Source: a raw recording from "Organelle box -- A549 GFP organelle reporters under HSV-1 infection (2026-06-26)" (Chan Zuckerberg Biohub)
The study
Live A549 human lung adenocarcinoma cells, each well carrying one GFP-tagged organelle marker, are left uninfected or infected with mCherry-tagged herpes simplex virus 1 (HSV-1) at MOI 3 and imaged every 3 h on a spinning-disk confocal. The collection pairs organelle reporters with label-free, DNA and virus channels.

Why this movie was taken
It is one field of the uninfected control (well A3; 9 control fields and 32 infected fields were filmed with this marker). It was not chosen for what it shows and may be uneventful. Top left: GFP-tagged SLC3A2, a plasma membrane marker, maximum projection that may not span the whole cell depth. Top right: label-free phase, one plane. Bottom left: the virus's mCherry, which fills infected cells, one plane. Bottom right: Hoechst (DNA), one plane. 0.352 µm per pixel. Seven frames, at 0, 3, 6, 9, 12, 15 and 18 h after virus was added to the infected wells; no clock is printed. Cells can move, divide or detach unseen between frames. Fluorescence is shown with gamma 0.7 and fixed contrast, and the brightest parts can saturate. Bleaching, drift and focus are uncorrected. Fields of one well may overlap and are not independent replicates.

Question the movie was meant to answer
How do the plasma membrane marker, cell shape and number, and nuclei look and change over 18 h without virus, as a baseline for the infected wells?

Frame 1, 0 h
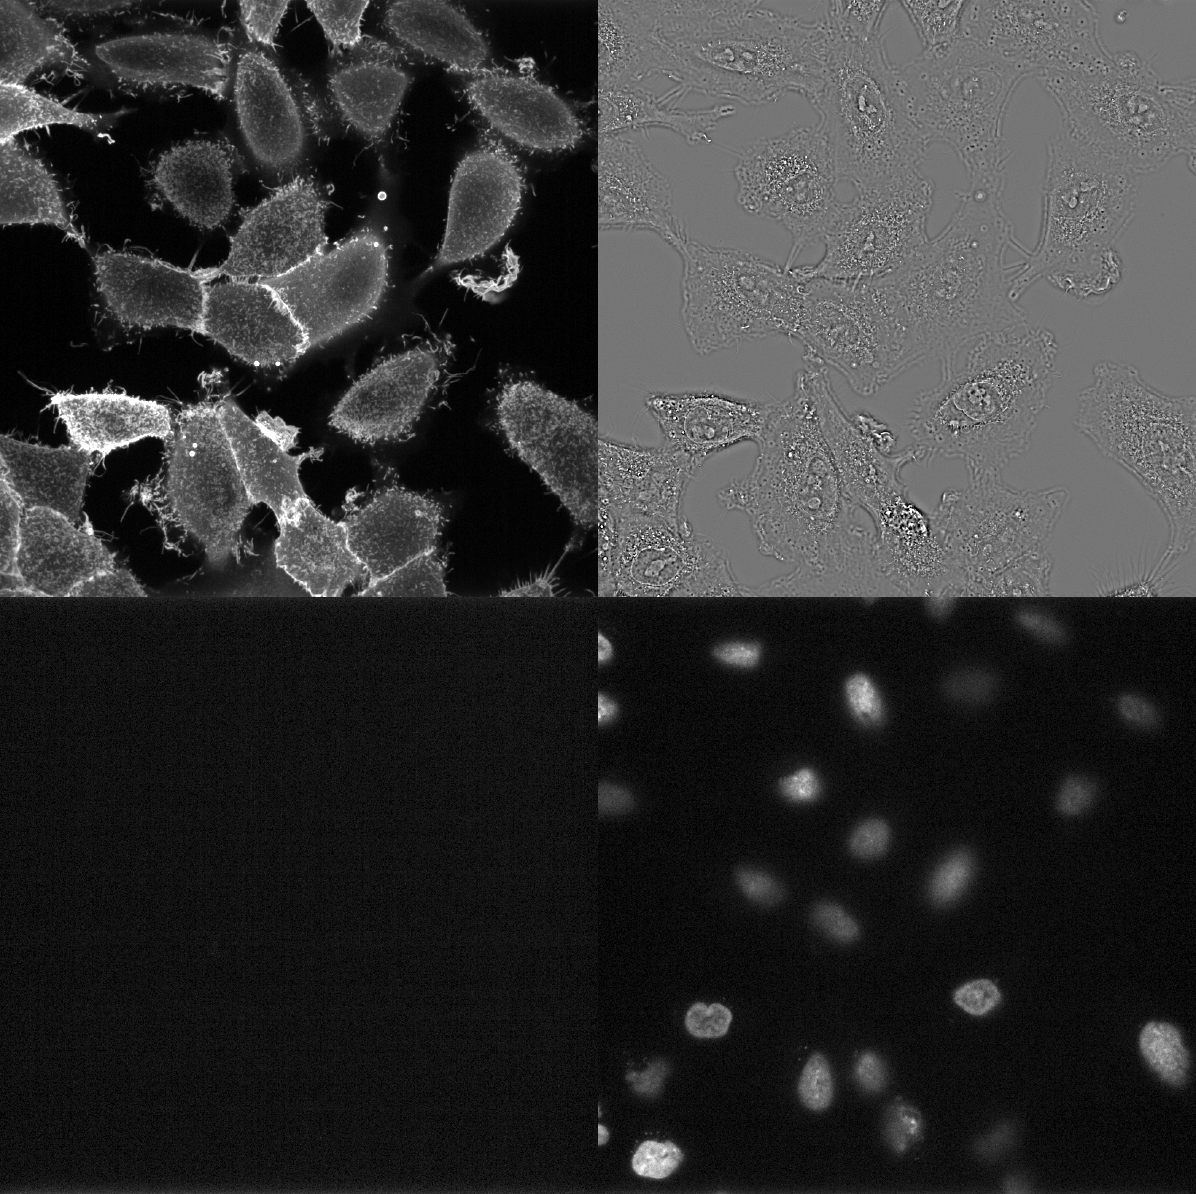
These A549 cells carry GFP on SLC3A2 (CD98hc), a single-pass glycoprotein that, in other work, escorts amino acid transporters such as LAT1 to the surface [PMC10562705] and binds integrin β subunits [PMC3879186]. Its signal therefore reports where surface membrane lies and how it is folded. Without virus, the cells should go on spreading, migrating and dividing, giving the baseline against which HSV-1-induced rounding or contact loss can be judged.

At 0 h the culture is subconfluent. SLC3A2 outlines look like small islands and single cells, but phase shows thin lamellae spreading beyond many of them and touching neighbours. About a quarter of the field is bare in phase, against about 40% without SLC3A2 signal, so the projection probably misses the lowest membrane. SLC3A2 dots the upper surfaces, consistent with microvilli, and extends along fine filopodia and retraction fibre-like processes. It is brightest in ruffles and along contacts, where two membranes are stacked edge-on, so brightness there need not mean enrichment.

Nuclei are mostly smooth interphase ovals with visible nucleoli in phase; their unequal Hoechst brightness partly reflects focus. One compact, strongly SLC3A2-positive cell has a notched nucleus. In the lower island, a dense granular mass holds bright Hoechst fragments over a dim, hazy nucleus: a dying cell, or an apoptotic body lying on a living one. I see no clear mitosis, and the mCherry channel is empty, as expected without virus.

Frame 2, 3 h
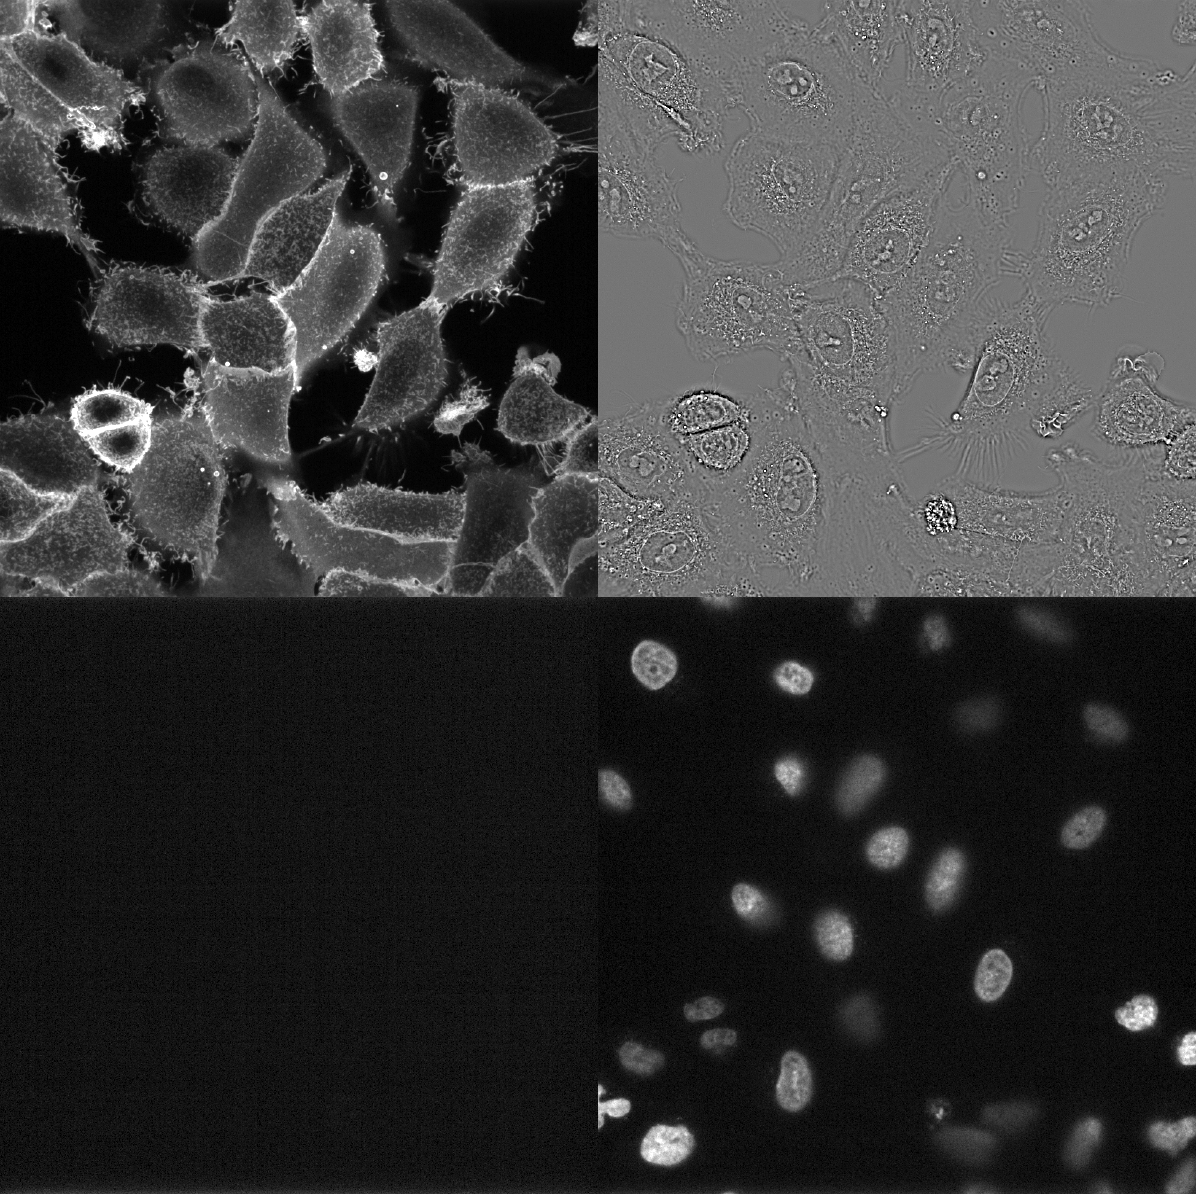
One cell has divided: the compact, strongly SLC3A2-positive cell with the notched nucleus is replaced by a rounded pair of daughters, each with a nucleus about half the area of the parent's (roughly 95 against 170 µm²). The straight bright line between them is the new interface left by cytokinesis, where two membranes meet. They have probably only recently left mitosis, as they have not respread. At the right edge, two compact cells with small nuclei stand where one large cell was, possibly a second division.

Elsewhere the cells move and build contacts. A cell from the lower island has probably migrated up to join the central one, and two cells at upper right now share a bright seam. Below them, a single cell has shifted toward its neighbour and touches it at a tapered tip, with a fan of probable retraction fibres where it sat.

The granular mass in the lower island is now a compact ball about 12 µm across that still holds Hoechst fragments, while intact nuclei lie beside it. This supports an apoptotic body already formed by 0 h next to living cells. With mCherry still empty, this is background turnover.

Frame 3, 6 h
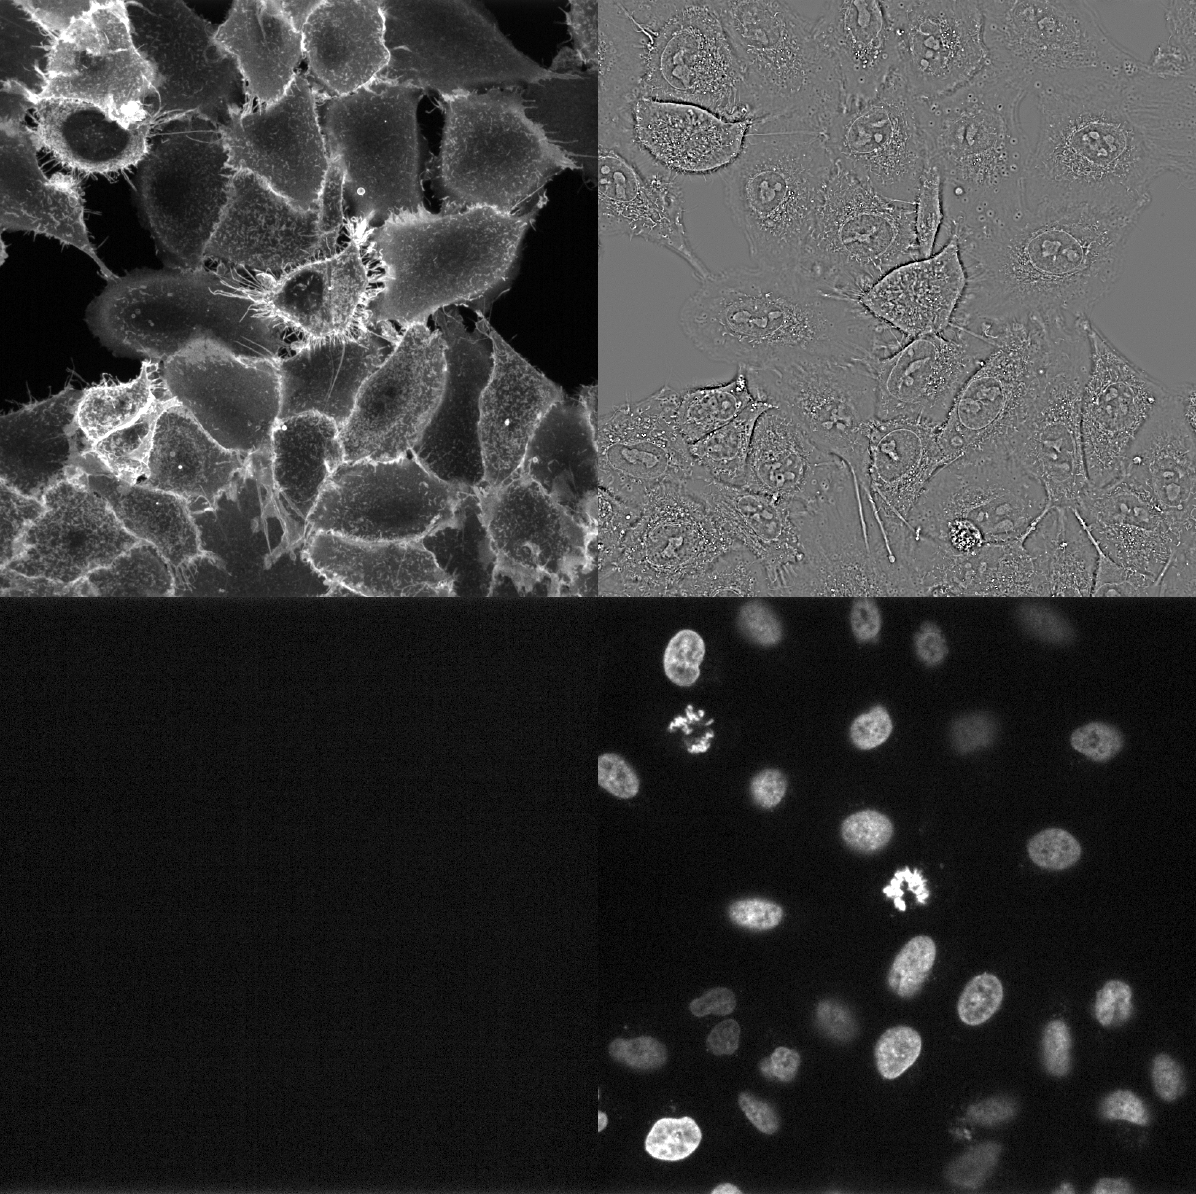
Two cells are now in mitosis, one in the central island and one at upper left. Each has Hoechst-bright chromosomes condensed into a broken ring and no nuclear outline or nucleoli in phase, so the envelope has probably broken down. The rings fit prometaphase, when chromosomes gather around the forming spindle, though a metaphase plate seen end-on could look similar. Both cells have drawn in their margins, leaving SLC3A2-rich fibres still tethered to neighbours and substrate. In other cells, such fibres guide spindle orientation and respreading. Their brighter signal probably reflects membrane folded into a smaller outline; the dark patches may be cell tops above the projected range.

The 3 h daughters have begun to flatten, with more angular outlines and larger nuclei, while staying in contact, which supports recent division. Elsewhere, cells have moved into much of the central gap, forming longer shared borders.

The apoptotic ball persists, and mCherry remains empty: rounding and bright SLC3A2 can arise from mitosis alone.

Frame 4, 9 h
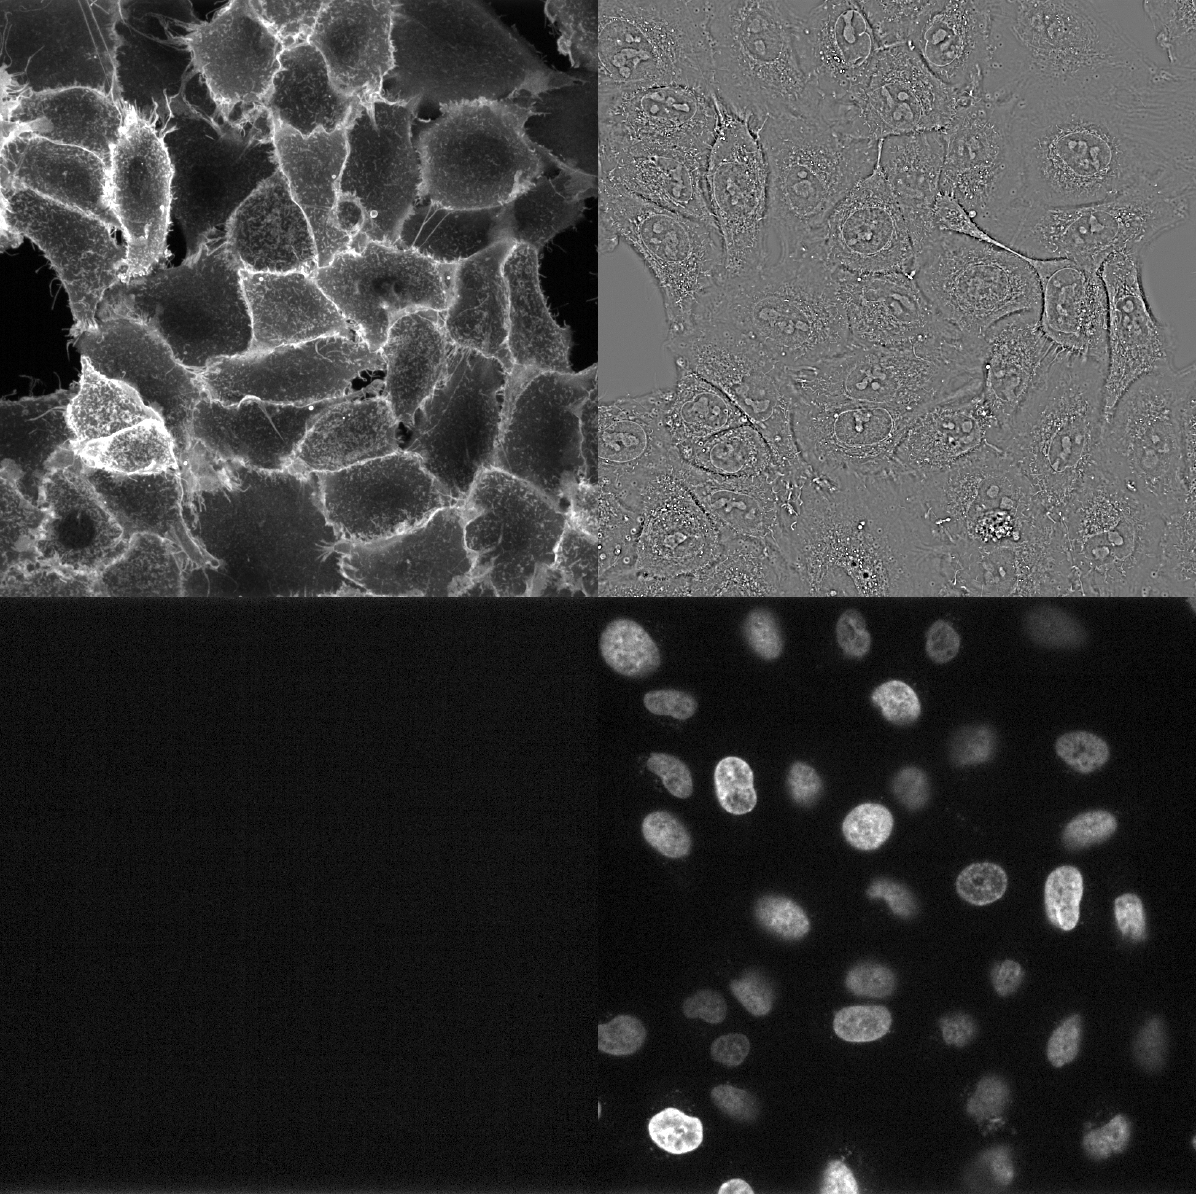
Both 6 h mitoses have finished: no condensed chromosomes remain, and every visible nucleus looks like interphase. At upper left, two cells with small, indented nuclei of matching area (about 155 µm² each) now lie side by side where the ring was, sharing an SLC3A2-lined border; they are probably its daughters, already respread. The central pair is harder to assign because neighbours have rearranged. Their dark patches and fringes of fibres have gone, consistent with rounding that reverses as cells re-adhere.

Division and migration are turning the islands into a nearly continuous sheet. More nuclei occupy the field, and only about 4% of it is still bare in phase, mainly at the left and right margins with small holes between central cells. The strongly SLC3A2-positive cell above the upper-left mitosis has apparently slid past it. The 3 h daughters stay together and bright, so high signal can outlast rounding.

Apoptotic debris lies on the SLC3A2 border between two neighbours, close to one nucleus. Nothing here shows that either cell has engulfed it. mCherry remains empty.

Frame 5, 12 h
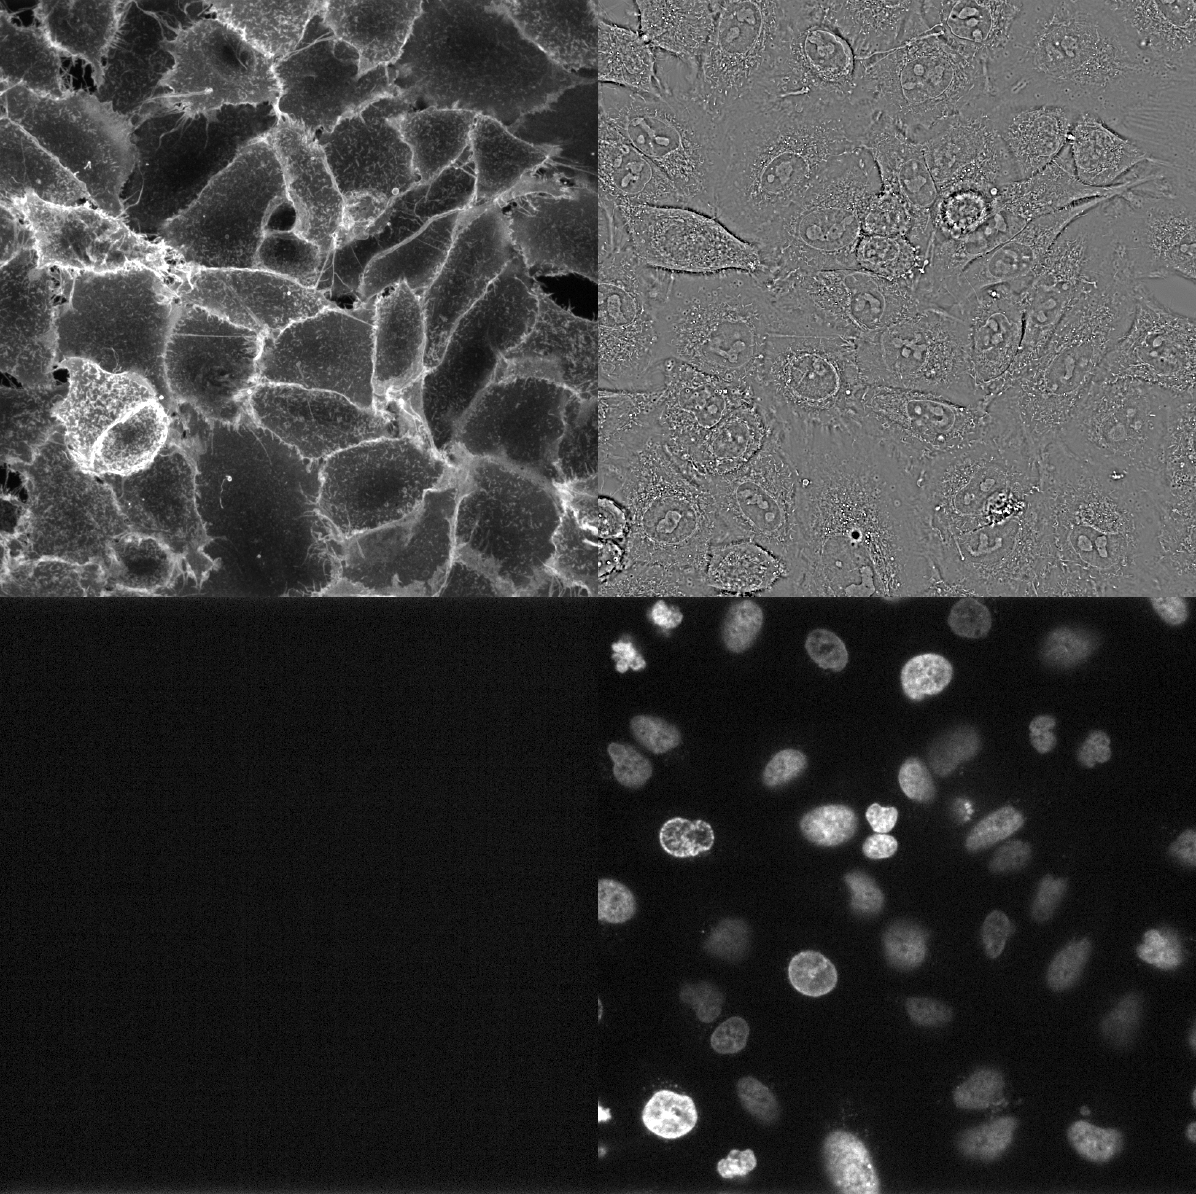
The sheet is dividing at several stages at once. The strongly SLC3A2-positive cell with the indented nucleus is probably entering mitosis: its chromatin has condensed into threads and a bright peripheral rim, nucleoli can no longer be made out in phase, and the nuclear outline persists, which fits prophase. It has probably turned about a quarter turn and moved into the closing left gap, drawing in its margins and leaving SLC3A2-rich fibres.

Other cells have just finished. In the upper centre, one large cell has given way to two small, granular cells with bright, closely paired nuclei, which fits daughters just out of telophase. SLC3A2 outlines them but leaves their interiors dark, one almost black, although phase shows a cell there; this supports tops lying above the projected range. At the lower-left edge a rounded pair meets at a straight boundary, probably another late division. At upper right, two flatter daughters with lobed nuclei probably replace another large cell, so they are likely further into respreading. Lumpy, bright nuclei at the upper-left corner and lower edge suggest more recent divisions. The 3 h daughters remain bright and paired, so their signal probably reflects high expression.

Less than 1% of the field is now bare in phase. A rounded, granular ball with Hoechst fragments sits in the upper centre, probably a second apoptotic cell. mCherry stays empty.

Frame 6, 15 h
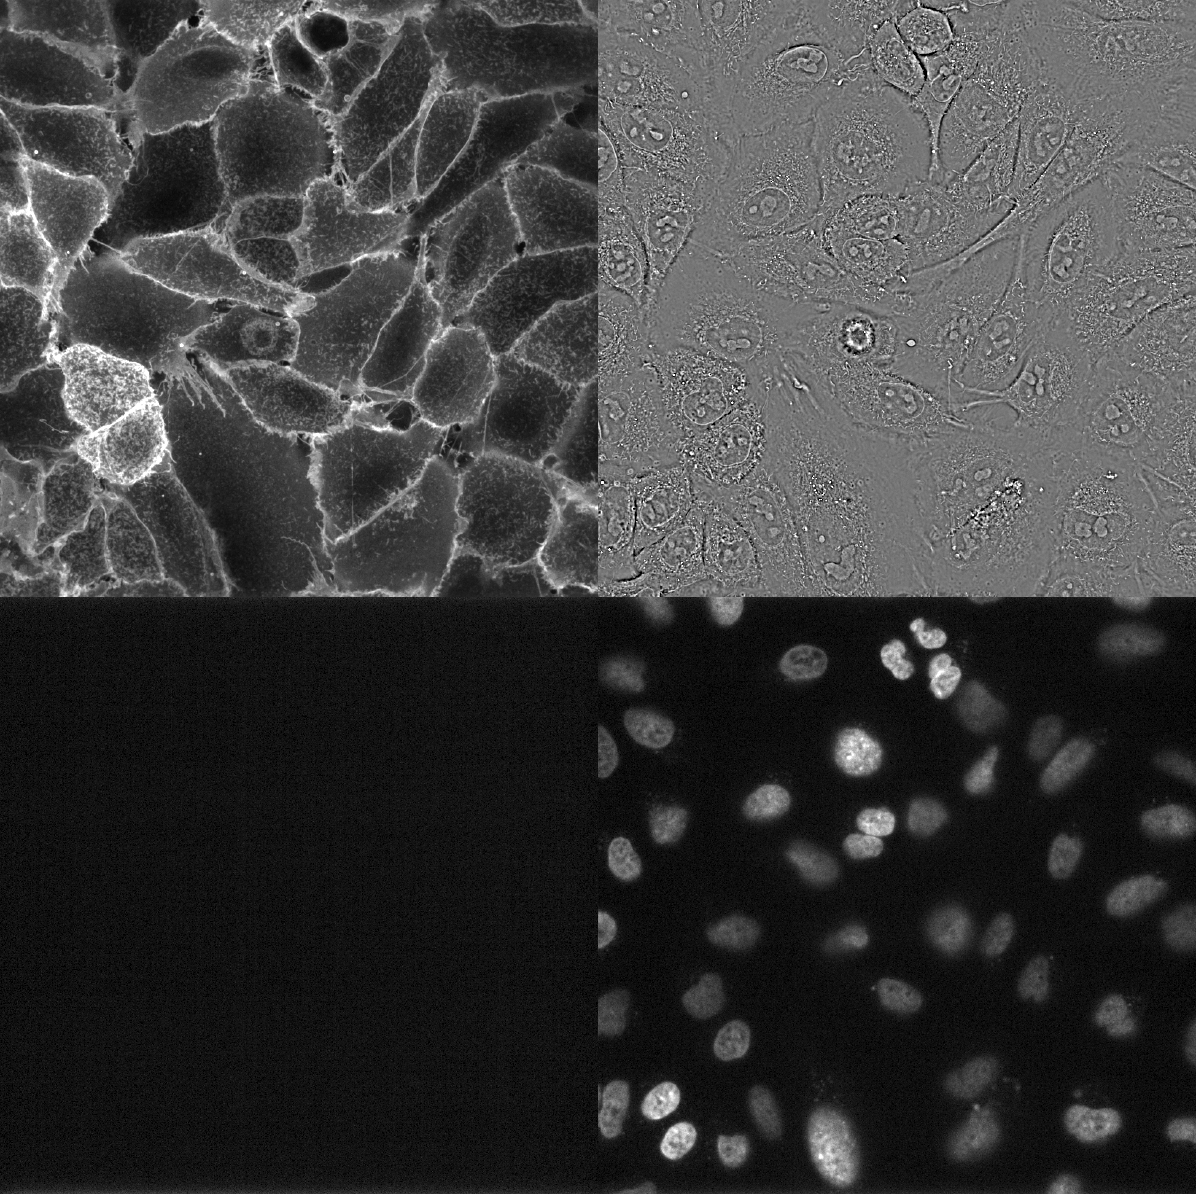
The sheet is still proliferating after closing its gaps. At the left edge, two adjoining cells with nuclei of matching area (about 137 µm² each) lie where the cell with the indented nucleus was in prophase; they are probably its daughters, already respread. Their SLC3A2 signal is close to that of neighbours, so much of that cell's earlier brightness probably came from its compact, folded shape. Near the lower-left edge, two small, matched nuclei in adjoining cells replace one large, very bright nucleus, fitting a division with that nucleus probably in G2 at 12 h. In the upper centre, three bright, lobed nuclei in compact cells suggest at least one more recent division, though the parents are uncertain.

The closely paired daughters seen at 12 h have larger, smoother nuclei. SLC3A2 now covers their formerly dark interiors, supporting flattening back into the projected range. The bright 3 h pair stays together as angular neighbours.

A smaller dense ball now overlies a central cell's nucleus, ringed by SLC3A2 as if membrane rises around it. It lies nearly 60 µm from the 12 h apoptotic cell and shows no clear Hoechst fragments, so it may be a different body, or the same one carried or floated there. The older debris is strung along its cell border. mCherry remains empty.

